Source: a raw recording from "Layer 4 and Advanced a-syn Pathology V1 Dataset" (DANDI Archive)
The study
Alpha-synuclein preformed fibrils, which seed Lewy-like aggregates, were injected into mouse primary visual cortex (V1), and neuronal calcium was imaged there in vivo, in layer 4 at 3-6 months and in another mouse line at an advanced stage of pathology (11-13 months).

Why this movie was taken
It is one of many recordings in the collection, made to follow activity after injection; it was not picked for what it shows and may be uneventful. It is a spontaneous activity run in a live Scnn1a-Cre:GCaMP8s mouse, 6 months after injection; the file does not say whether fibrils or control. GCaMP8s, mainly in layer 4 excitatory neurons, brightens when they fire; it does not label aggregates. Left: two-photon fluorescence. Right: the same field as dF/F above each pixel's 30th percentile in this clip, black 0% to white +98%; fine speckle is noise, embossed edges are tissue motion. Excerpt of 59.6 s (raw frames 621-1220 of 3000, 10 per second), four averaged per frame, so 0.4 s per frame and brief events are blurred. Frames were rigidly aligned and smoothed; contrast is fixed. Scale not recorded; the view may be rotated or mirrored.

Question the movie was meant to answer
What spontaneous calcium activity do the labelled V1 neurons show, where and when?

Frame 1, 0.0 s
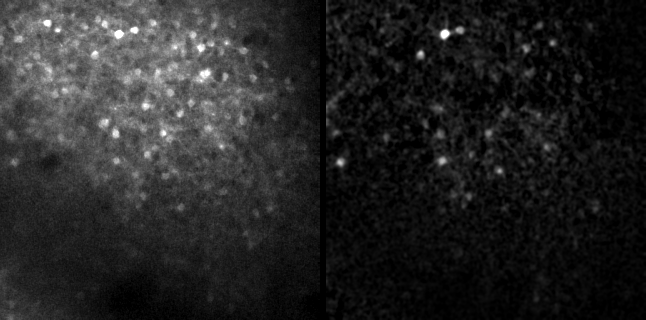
These are mainly layer 4 excitatory neurons of mouse visual cortex, the cells that receive much of the thalamic visual input and pass it on, largely to layer 2/3. Recurrent excitation and local inhibition shape their firing, so they remain active without a programmed stimulus. Each spike opens voltage-gated calcium channels, and GCaMP8s brightens as it binds the incoming calcium; decay is slower than the spike, so a 0.4 s frame reports recent firing rather than single spikes. The recording probes whether spontaneous firing is sparse, clustered or synchronous 6 months after injection. Alpha-synuclein aggregates could alter synapses and excitability, but they are unlabelled here and this animal's treatment is not given.

Activity is now sparse and distributed: about a dozen somata stand above their own baselines, one very strongly, with silent neighbours between them, and no population-wide event is under way. Resting brightness is a poor guide to firing, since some bright somata show almost no dF/F while a dim cell at the edge of the labelled region is clearly active. The haze between somata is probably neuropil, dendrites and axons plus out-of-focus cells. The dark territory holds only a few faint somata and a small brighter group in its far corner, perhaps because of vessel shadow, weak expression or a different depth, so its quiet says little about the neurons there.

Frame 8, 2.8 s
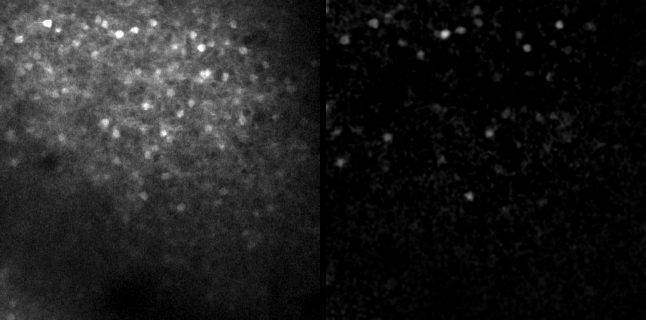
Activity passes from one subset of layer 4 cells to another rather than spreading across the population. The strongest cell weakens but stays well above baseline throughout. GCaMP8s after a brief burst would usually fade sooner, so this neuron probably keeps firing. Its neighbour and two somata deeper in the labelled region lose most of their signal within about a second, as expected once spiking stops and calcium is pumped out, although the neighbour still shows a weak signal at the end.

Meanwhile, several separate somata, mostly in the densely labelled part, rise at different times. One near the lower edge of labelling is clear by 1.6 s and remains active. No travelling front links them, which suits cells driven by partly independent inputs.

The diffuse signal drops by 0.8 s, partly returns, then is low again at 2.8 s. Shared neuropil input could do this, but slight focus shifts could too.

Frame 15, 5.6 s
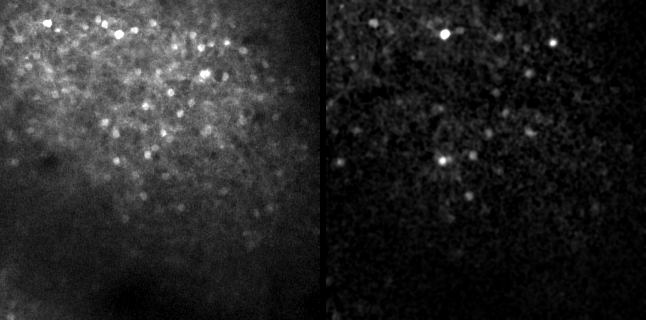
Layer 4 firing stays sparse, but the active subset turns over and a few cells now fire harder. The persistently active neuron strengthens again from 3.6 s and stays bright. Renewed brightening requires fresh calcium entry, so this supports the earlier reading of continued firing over slow decay.

Two widely separated somata, one near the side edge of labelling and one at its lower border, go from faint to bright at 4.0 s and hold that level to 5.6 s, which suggests repeated spiking. Their near-coincident onset could reflect shared input or chance; one pairing cannot tell. Other cells respond more briefly. One builds from 3.2 s and fades after 4.8 s, while another, silent at 4.0 s, is clear at 4.8 s and mostly gone by 5.6 s, as after a short burst. Several cells active at 2.8 s fall quiet.

Weak diffuse signal grows by 5.2–5.6 s, perhaps neuropil input, though focus drift remains possible. Most somata do not join in.

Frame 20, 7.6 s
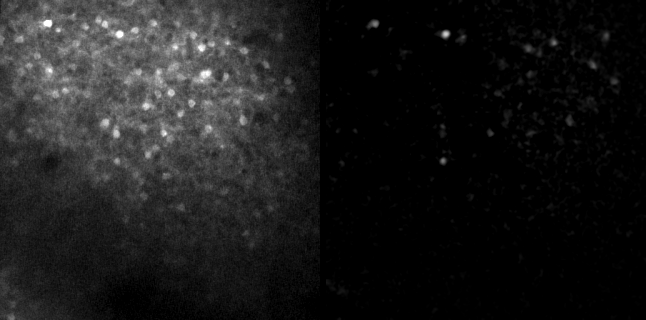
Layer 4 firing winds down over this interval, with little recruitment to replace it. The two distant somata that switched on together at 4.0 s now fade gradually, the side-edge cell from about 6.0 s and the lower-border cell mostly after 6.4 s. Their firing has probably slowed or stopped, leaving calcium to be pumped out and GCaMP8s to release it. The overlapping decline keeps shared input possible but does not establish it. Smaller responders near the lower border also fall quiet. The persistently active neuron holds until about 7.2 s, then weakens without going silent, while another soma near it strengthens at 6.4–6.8 s before easing off, so the remaining cells still vary separately.

The abrupt loss of diffuse signal at 7.6 s is harder to read as neuropil falling silent. Bright resting somata, the spaces between them and the dark territory all dim together, by about 8–12%, so most of the drop is common to the whole field, and it exaggerates the last step of the somatic decline. The pattern of resting somata also changes modestly here, so a small shift of imaging plane may contribute.

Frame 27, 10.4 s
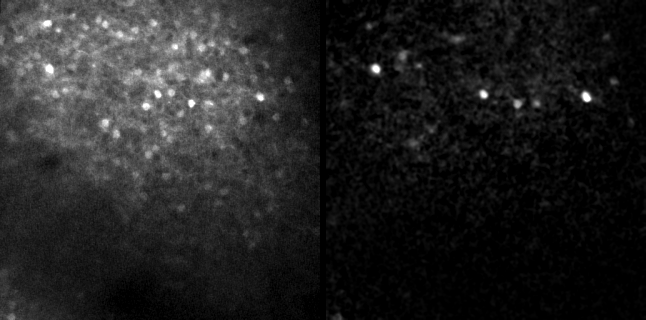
The layer 4 population hands activity to a new small subset, so the quietening at 7.6 s was turnover rather than the start of a silent state. Three well-separated somata, one near each side of the labelled region and one in its middle, come on between 8.0 and 8.8 s and are the strongest signals at 10.4 s. The middle one rises steeply by 8.4 s and stays high, which suggests repeated spiking. One side cell rises by 8.4 s and then roughly holds, while the other climbs more slowly and is still rising at 10.4 s. Both seem to dip at 9.6 s, but the whole field is dimmest then, so that dip is not evidence of a pause and a second burst. Their staggered onsets allow loosely shared drive but not one synchronous event. The middle cell's immediate neighbour rises only weakly and fades, so proximity does not ensure shared firing.

The neuron that was brightest at 7.6 s sinks nearly to baseline, as expected once spiking stops.

Diffuse signal rises at 8.8 and 10.4 s but is low between. One weak soma varies with it, as does the field as a whole, so this need not be neuropil input.

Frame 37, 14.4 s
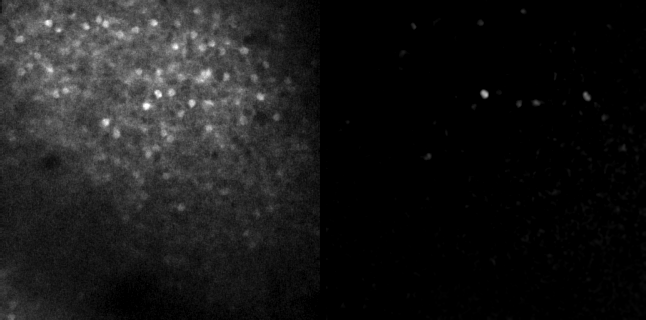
The three strongly active layer 4 neurons switch off on separate schedules, which argues against a single input controlling the whole length of their response. One side cell fades steadily and is weak by 12.4 s, as expected when spiking stops and calcium is cleared. The other stays bright until about 13.6 s, so it probably keeps firing before it falls steeply to a weak signal at 14.4 s. The middle cell sinks to about half its peak by 12.0 s, holds there, then brightens again from 14.0 s. Because its surroundings darken at that moment, this probably reflects a new burst.

Recruitment continues, mostly weaker or brief: two somata near the middle cell respond in turn, one strongest at 11.6–12.0 s and the other at 13.2 s, while a soma near the side edge flares at 11.2 s and is mostly gone by 11.6 s.

The diffuse signal collapses at 14.4 s, but inactive somata, the gaps between them and the dark territory all dim by roughly 9–13%, so this is a change of the whole field rather than sudden population silence. It exaggerates the side cell's final drop only in part. Resting somata look sharper mainly because the sideways smear of 12.4–13.6 s has ended.

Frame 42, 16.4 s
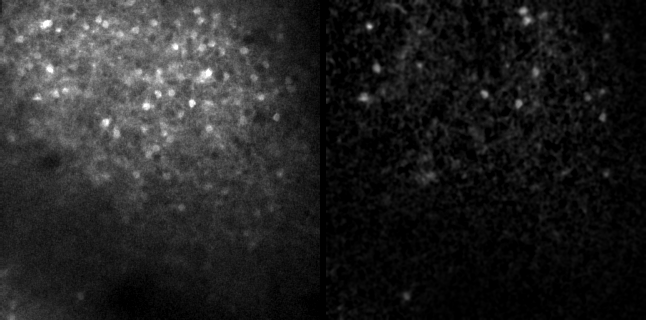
Layer 4 firing recovers as a more distributed pattern, with new cells joining over about two seconds rather than in one burst. The middle neuron stays bright until 15.2 s, then fades stepwise, as expected when its renewed burst ends and calcium is cleared. A soma at the upper edge of the dense labelling switches on at 14.8 s, peaks at 15.2 s and then eases; its neighbour is clear only by 16.4 s. A distant side cell and one near the middle neuron brighten together at 15.6 s, and several scattered weaker somata follow, so drive is probably broader but still loosely timed.

A soma inside the dark territory lights up at 16.0–16.4 s, so labelled neurons there also fire.

Diffuse signal returns at 15.6 s on one side and covers most of the labelled region by 16.4 s. Rising neuropil input could accompany this recruitment, but the dark territory and inactive somata brighten along with it, so much of the change belongs to the whole field and should not be read as a spreading wave.

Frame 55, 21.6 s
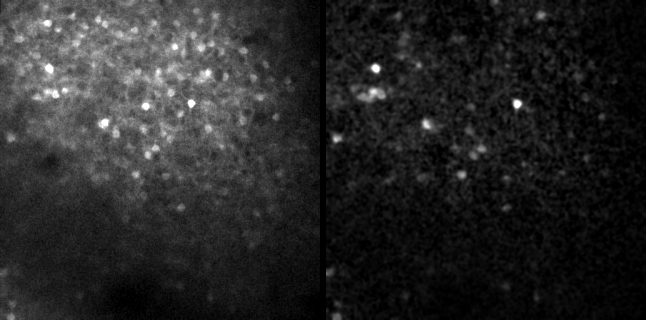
Layer 4 firing shifts from scattered, weak responses to fewer, stronger and repeated ones. One central neuron peaks at 17.2 s, declines to a modest signal by 19.2 s, then brightens even more strongly at 20.0 s and stays high. That second rise needs fresh calcium entry, so it probably fired two separate bursts. Another neuron, nearer the side edge, strengthens by 17.6 s and remains bright with a brief dip, suggesting sustained spiking. A third flares at 18.0–18.4 s but is weak by 19.2 s.

New recruitment is more local: adjacent somata near the sustained cell, one of which had already peaked at 17.6 s, form an active cluster by 21.6 s, while a previously quiet cell switches on at 20.8 s and weaker ones follow near the lower border. Neighbours could share input here, though overlapping neuropil may exaggerate their coupling.

Diffuse signal falls at 20.0 s just as the central neuron surges, so somatic bursts need not track it. The sparse, dark territory is also active: its first soma stays on until about 19 s, and several others there respond weakly from 17–19 s, some of them still active at 21.6 s.

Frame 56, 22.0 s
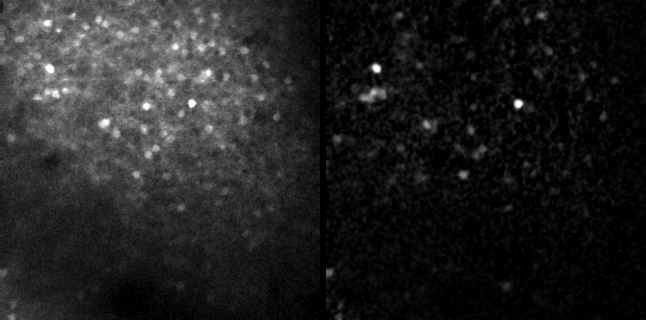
The layer 4 ensemble begins to thin out, with its weaker members fading while the two strongest neurons stay active. The central neuron and the sustained cell nearer the side edge remain near the top of the dF/F range, so both probably keep firing, although a modest decline could be hidden at that ceiling. The adjacent somata of the local cluster dim together but stay above baseline, as do the cell between the two strong neurons, a soma at the side edge and the close pair toward the lower border. This fits spiking that has slowed or stopped, with calcium now being cleared.

The cluster's joint decline keeps shared input possible but adds little support, because distant cells dim in the same 0.4 s and the tissue shifts slightly, so a small focus change may contribute. No strong new responder replaces them; one soma near the pair is at most slightly brighter.

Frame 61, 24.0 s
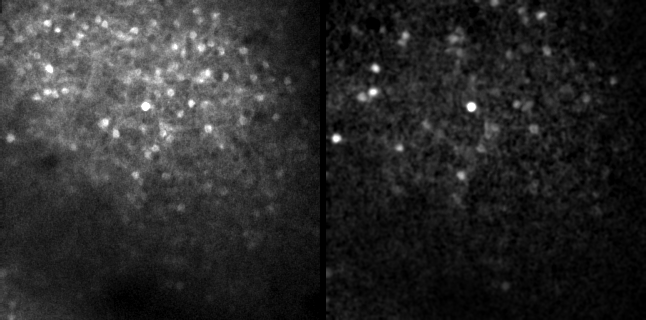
The layer 4 population replaces its leading cells, so the thinning at 22.0 s was turnover again. The central neuron declines steadily to a weak signal by 24.0 s, as expected once its second burst ends and calcium is cleared. A neuron between it and the sustained cell, bright at rest but with little dF/F, switches on within one 0.4 s step at 22.8 s and stays near the display ceiling, which suggests a strong burst followed by continued spiking. The sustained cell eases only slightly.

The local cluster now separates: one soma strengthens from 22.8 s while those beside it fade, and one neighbour reappears weakly at 24.0 s. This weakens the case for one input driving them all. The side-edge soma nearly goes quiet by 22.8 s, then surges over the next two frames, so it needs fresh calcium entry.

Diffuse signal and scattered weak somata rise by 24.0 s; broader neuropil input or a focus shift could explain this.

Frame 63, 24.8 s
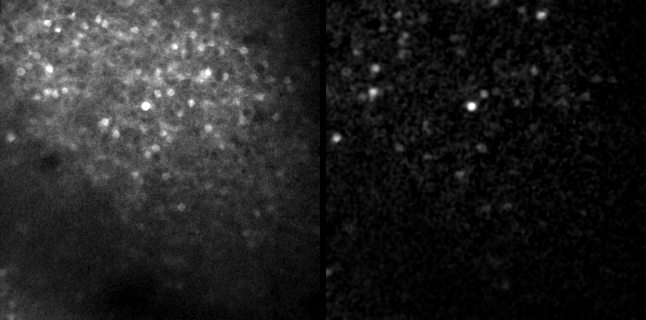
Layer 4 activity contracts to a few neurons, with the strong recent responders easing off at different rates. The neuron that switched on at 22.8 s stays near the display ceiling, so it has probably kept spiking, although the ceiling could hide a small decline. The side-edge soma holds its surge through 24.4 s and then dims by 24.8 s, as expected once a burst ends and calcium is cleared. The leading cells of the local cluster weaken but remain active, several weaker somata toward the lower border fade, and an upper-edge soma that joined at 24.0 s holds steady.

A close neighbour of the brightest neuron appears faintly at 24.4 s and is clearer at 24.8 s. Because its surroundings darken at that step, a small new burst is the likelier reading. The diffuse signal falls sharply then without disappearing. Inactive somata, the spaces between them and the dark territory dim by similar fractions while resting cells keep their pattern, so this is mainly a change of the whole field. It exaggerates the widespread dimming, and the true fall in firing is probably smaller.

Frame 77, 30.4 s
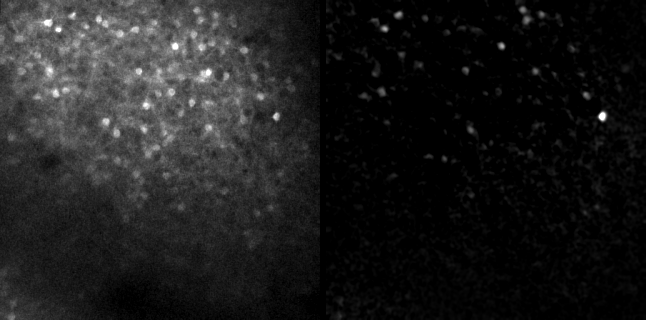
Layer 4 firing moves first to the upper edge of the field and then to one dominant responder at the far edge of dense labelling. The cell that led at 24.8 s falls sharply and is weak by 26.0 s, as expected once spiking stops and calcium is cleared. Several upper-edge somata carry modest, sustained signals from about 25.6 s, when little else is strongly active. The leader's close neighbour, only doubtful at 24.8 s, rises between 27.6 and 28.0 s and holds to about 28.8 s, so it does fire, but mostly after the leader has faded. Adjacent cells again take separate turns.

Two somata on the opposite side of the dense labelling strengthen by 28.0 s. The far-edge neuron, weak at 28.4 s, surges from 28.8 s together with a nearby soma; the partner then fades while it stays near the display ceiling, so shared onset drive is possible but firing probably continues in only one. The older local cluster lingers as weak signal.

At 30.4 s diffuse signal drops as the whole field dims, and soma edges look embossed, so this probably exaggerates the widespread fading.

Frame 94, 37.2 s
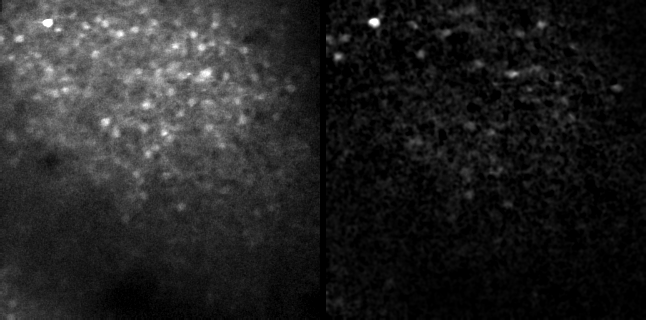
Layer 4 activity passes through a weak, scattered phase, then builds along the upper edge and ends concentrated in one corner cell at the opposite end of the dense labelling. The far-edge neuron dims sharply by 31.6 s and is no longer distinct by 32.8 s, as expected when spiking stops and calcium is cleared. Central and upper somata then respond modestly: one central soma peaks near 32.8 s and fades over the next second or so, while another cell is clear at 32.8 s, weak at 33.6 s and visible again at 34.8 s, perhaps after a second small burst.

Three corner somata, at most faint at 34.8 s, come on one after another, at about 35.2, 35.6 and 36.0 s, and are strongly active together by 36.0 s. Several separate somata along the upper edge respond in the same two seconds, one peaking only at 36.4 s. Recruitment is therefore broader than the corner and staggered, which fits loosely shared input or recurrent excitation. By 37.2 s one corner cell stays near the display ceiling while the others fade, so firing probably continues mainly in that cell. It was bright at rest with little dF/F at 30.4 s.

Diffuse signal rises at 37.2 s, but sideways-smeared somata indicate motion, so this is weak evidence for neuropil input.

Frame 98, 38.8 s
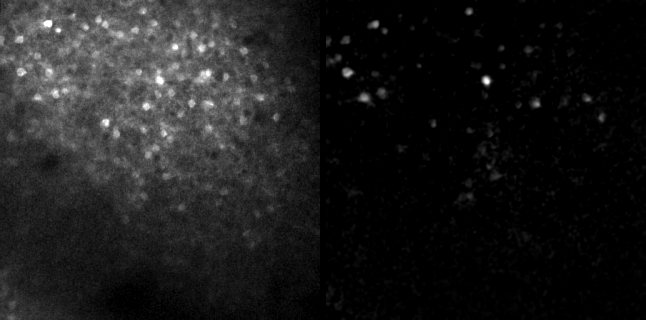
Layer 4 firing passes from the corner group to a central neuron and scattered cells. The corner neuron stays near the display ceiling through 37.6 s, then declines over about a second to a modest signal, as expected when spiking slows and calcium is cleared. Elsewhere, a soma toward the opposite side of the dense labelling brightens at 37.6 s and then weakens, while one at the upper edge peaks at 38.0 s, so these responses are again staggered.

The central neuron is weak at 38.4 s but near the ceiling at 38.8 s. Its steep rise while its surroundings darken supports a real burst.

Several somata below the corner cell, and two at the opposite edge, also become distinct by 38.8 s. Shared drive is possible. However, the sideways motion of the preceding two seconds ends just then, so resting somata look sharper, and diffuse signal falls as the whole field dims. Part of this apparent recruitment may therefore reflect steadier tissue, and the lost diffuse signal need not be lost neuropil firing.

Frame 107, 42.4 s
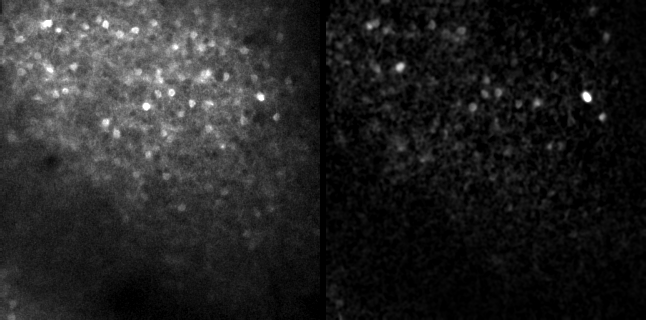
Layer 4 activity falls back to one dominant neuron, then passes through brief central responses to a strong burst at the side edge. The central neuron stays strong at 39.2 s but is weak by 40.0 s, as expected when its burst ends and calcium is cleared. Most other somata distinct at 38.8 s dim together at 39.2 s, and some reappear by 40.0 s. The whole field, including inactive somata and the dark territory, is about 10% dimmer at 39.2 s, which explains that shared dip without a pause in firing, whereas the central cell's persistence supports real firing.

Two nearby central somata respond in turn, one clearest at 40.8 s and the other at 41.2 s. A cell across the dense labelling brightens by 40.8 s, eases, then rises again from 42.0 s, probably after renewed spiking. The side-edge neuron holds a modest signal from 40.8 s and surges by 42.0 s, which needs strong new calcium entry. Its neighbour rises only weakly. Diffuse signal also grows, mostly away from that edge, so neuropil input or a further field-wide brightening could contribute.

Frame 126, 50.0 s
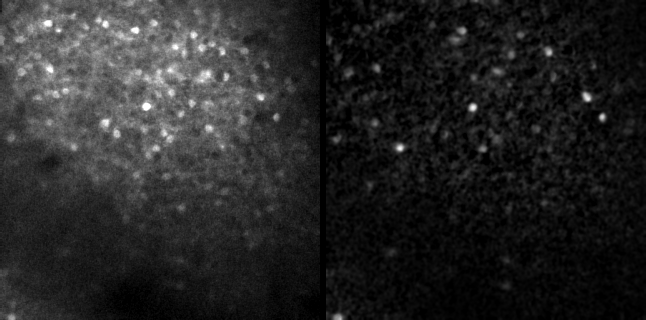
Layer 4 activity settles into a few neurons that fire repeatedly or for several seconds, while others join briefly. The side-edge neuron is strong through 45.6 s, dims by 46.4 s, recovers at 47.6 s, weakens and brightens again by 49.2 s, which needs repeated calcium entry. Its neighbour, weak at 42.4 s, becomes strong by 43.6 s and outlasts it at 48.8 s, so the pair overlaps without firing in lockstep. Their near-shared dip at 46.4–46.8 s comes while the rest of the field is bright, so dimming of the image cannot explain it and common input can.

In the centre, one soma flares at 42.8–44.0 s and then fades. The adjacent cell, modest then, surges by 46.4 s and stays bright to 50.0 s, probably through continued spiking. A lower-border neuron responds at 44.8 s, nearly falls quiet, and returns more strongly from about 48.4 s, a probable second burst.

The sparse territory joins in: a soma in its far corner is active from about 43 to 50 s, and another flashes at 47.6 and 48.8 s. Diffuse signal is highest at 42.8, 44.8 and 46.4 s, without population-wide recruitment.

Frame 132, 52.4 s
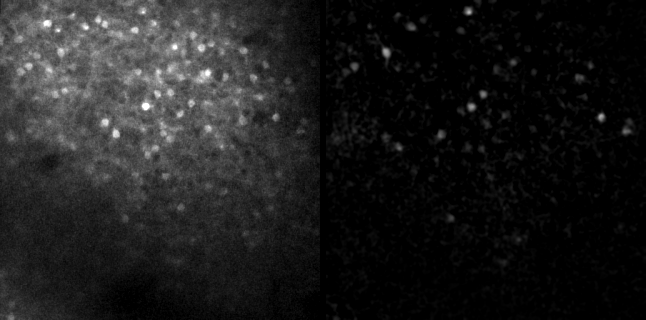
Layer 4 firing hands over again, as the leaders at 50.0 s wind down on separate schedules while neighbours and upper-edge cells join. The central neuron stays near the display ceiling until 51.2 s, then fades to a modest signal, as expected when sustained spiking slows and calcium is cleared. An adjacent soma, faint at 51.2 s, peaks near 52.0 s during that decline, so these close cells overlap but again take separate turns. The lower-border neuron weakens after 51.2 s.

The side-edge pair comes apart: one cell fades almost completely, while its outer partner nearly falls quiet by 51.2–51.6 s and rebounds by 52.0 s, probably with a new burst. An upper-edge soma comes on from 51.2 s and persists, and another upper cell goes from faint to bright between 52.0 and 52.4 s.

Diffuse signal is highest at 50.4–51.2 s, drops abruptly at 51.6 s and falls further at 52.4 s. Inactive somata and the dark territory dim by similar fractions, so this is chiefly a change of the whole field, with some tissue motion at 51.6–52.4 s. It may exaggerate the general dimming but does not explain these opposite changes in neighbouring cells.

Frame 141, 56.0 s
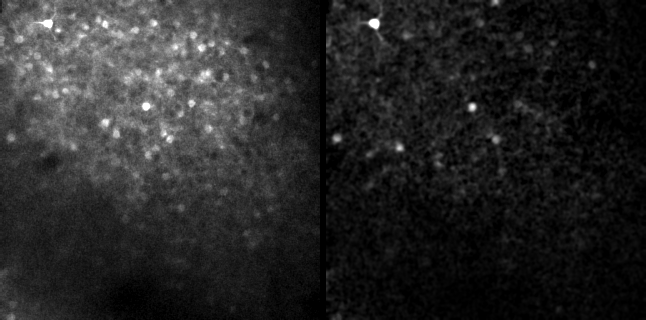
Layer 4 firing again passes to a new small set of cells, ending in one very strong responder. The side-edge pair and the upper-edge cells of 52.4 s mostly fade by 53.2–53.6 s. The whole field dims by about 10% at 53.2 s, which exaggerates their decline. A neuron beyond the central pair nonetheless surges at 53.6 s, then weakens from 54.4 s, as after a short burst.

A central neuron, modestly active at first, climbs to the display ceiling by 54.8–55.2 s, which requires fresh calcium entry. A soma at the opposite side edge peaks around 54.8 s, as does another upper-edge cell, while a lower-border cell strengthens through 55.6 s and holds. Meanwhile a corner neuron builds from 54.4 s to a saturated response by 55.6 s, and its proximal processes become visible at 55.6–56.0 s. Back-propagating spikes during an intense burst probably open dendritic calcium channels there.

Diffuse signal returns broadly by 56.0 s without comparable recruitment of most somata.

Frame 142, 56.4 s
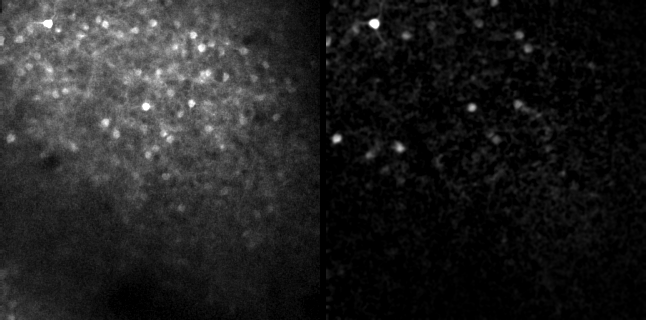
Layer 4 firing stays concentrated in a few neurons, which now diverge. The corner neuron's soma remains saturated, so its calcium is still very high. Its proximal processes dim, but only about as much as their surroundings, so this does not show that the burst has passed its peak or that dendritic calcium is clearing first. The central neuron slips further from the ceiling and a soma below it fades, as expected when spiking slows. The soma at the side edge on the corner cell's side instead brightens while its surroundings darken, which supports fresh calcium entry. The lower-border cell nearly holds its level.

Several somata across the dense labelling, most of them bright at rest, become clearer together as diffuse signal falls. The whole field dims by about 6% without a visible change in the resting pattern, so a plane shift is not needed. Since these cells rise against that dimming, small real responses are likely, although one 0.4 s step cannot show whether they share an input.

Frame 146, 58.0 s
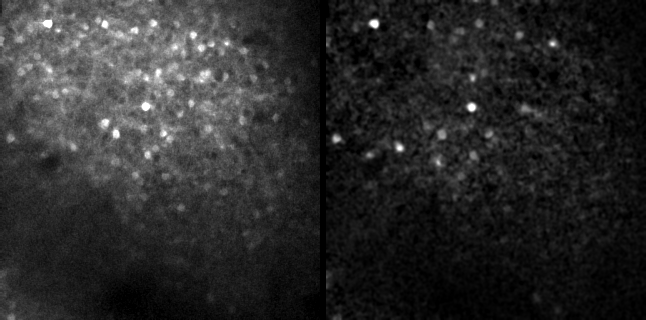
Layer 4 firing is renewed in the central neuron and spreads to a modest, loosely timed group below it. The central neuron recovers steadily to the display ceiling by about 57.6–58.0 s. Much of that rise comes before the diffuse signal returns, so fresh calcium entry, probably a second burst, explains it better than imaging changes alone. The corner neuron stays saturated, while its processes remain faintly visible to 57.2 s and are lost by 57.6 s, although the field is brightening; dendritic calcium may therefore be clearing before the soma's. The side-edge soma dims gradually after 57.2 s, as expected when its spiking slows.

An upper-edge soma builds from 57.2 s to a clear response at 58.0 s while its two neighbours fade, so nearby cells again fire separately. Several somata below the central neuron become distinct by 57.6 s, and one just above it appears only at 58.0 s. Loosely shared drive is possible, but diffuse signal grows at the same time. Some somata that sharpened at 56.4 s now fade while the field brightens, as expected when a brief response ends.

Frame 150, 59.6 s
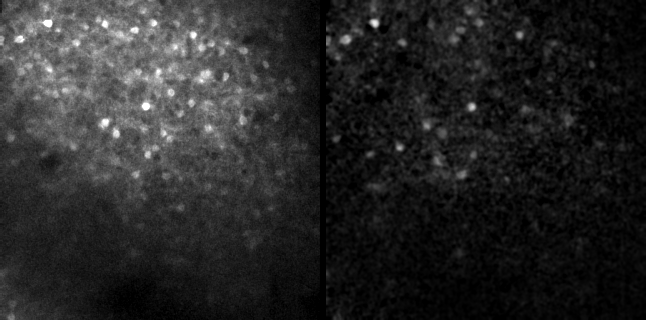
Layer 4 activity winds down in its leading cells while a few others take over, so the clip ends as it began, with sparse firing that keeps changing members. The central neuron stays at the display ceiling to 58.4 s, then fades smoothly, as do the side-edge soma and the lower-border cell, which fits spiking that has slowed and calcium being cleared. The upper-edge soma is nearly gone by 59.6 s, yet another upper cell strengthens from 58.8 s and holds. The corner neuron remains strong until it eases at the end.

A soma at the lower border of dense labelling appears at 59.2 s and persists, and two near the corner cell become clear at 59.6 s, probably with fresh bursts. An elongated signal to one side of the central neuron, perhaps a dendrite, fades after 58.4 s as diffuse signal also drops, so focus may contribute.

No population-wide event appeared in this minute; without the treatment or a comparison animal, this pattern cannot be tied to alpha-synuclein.

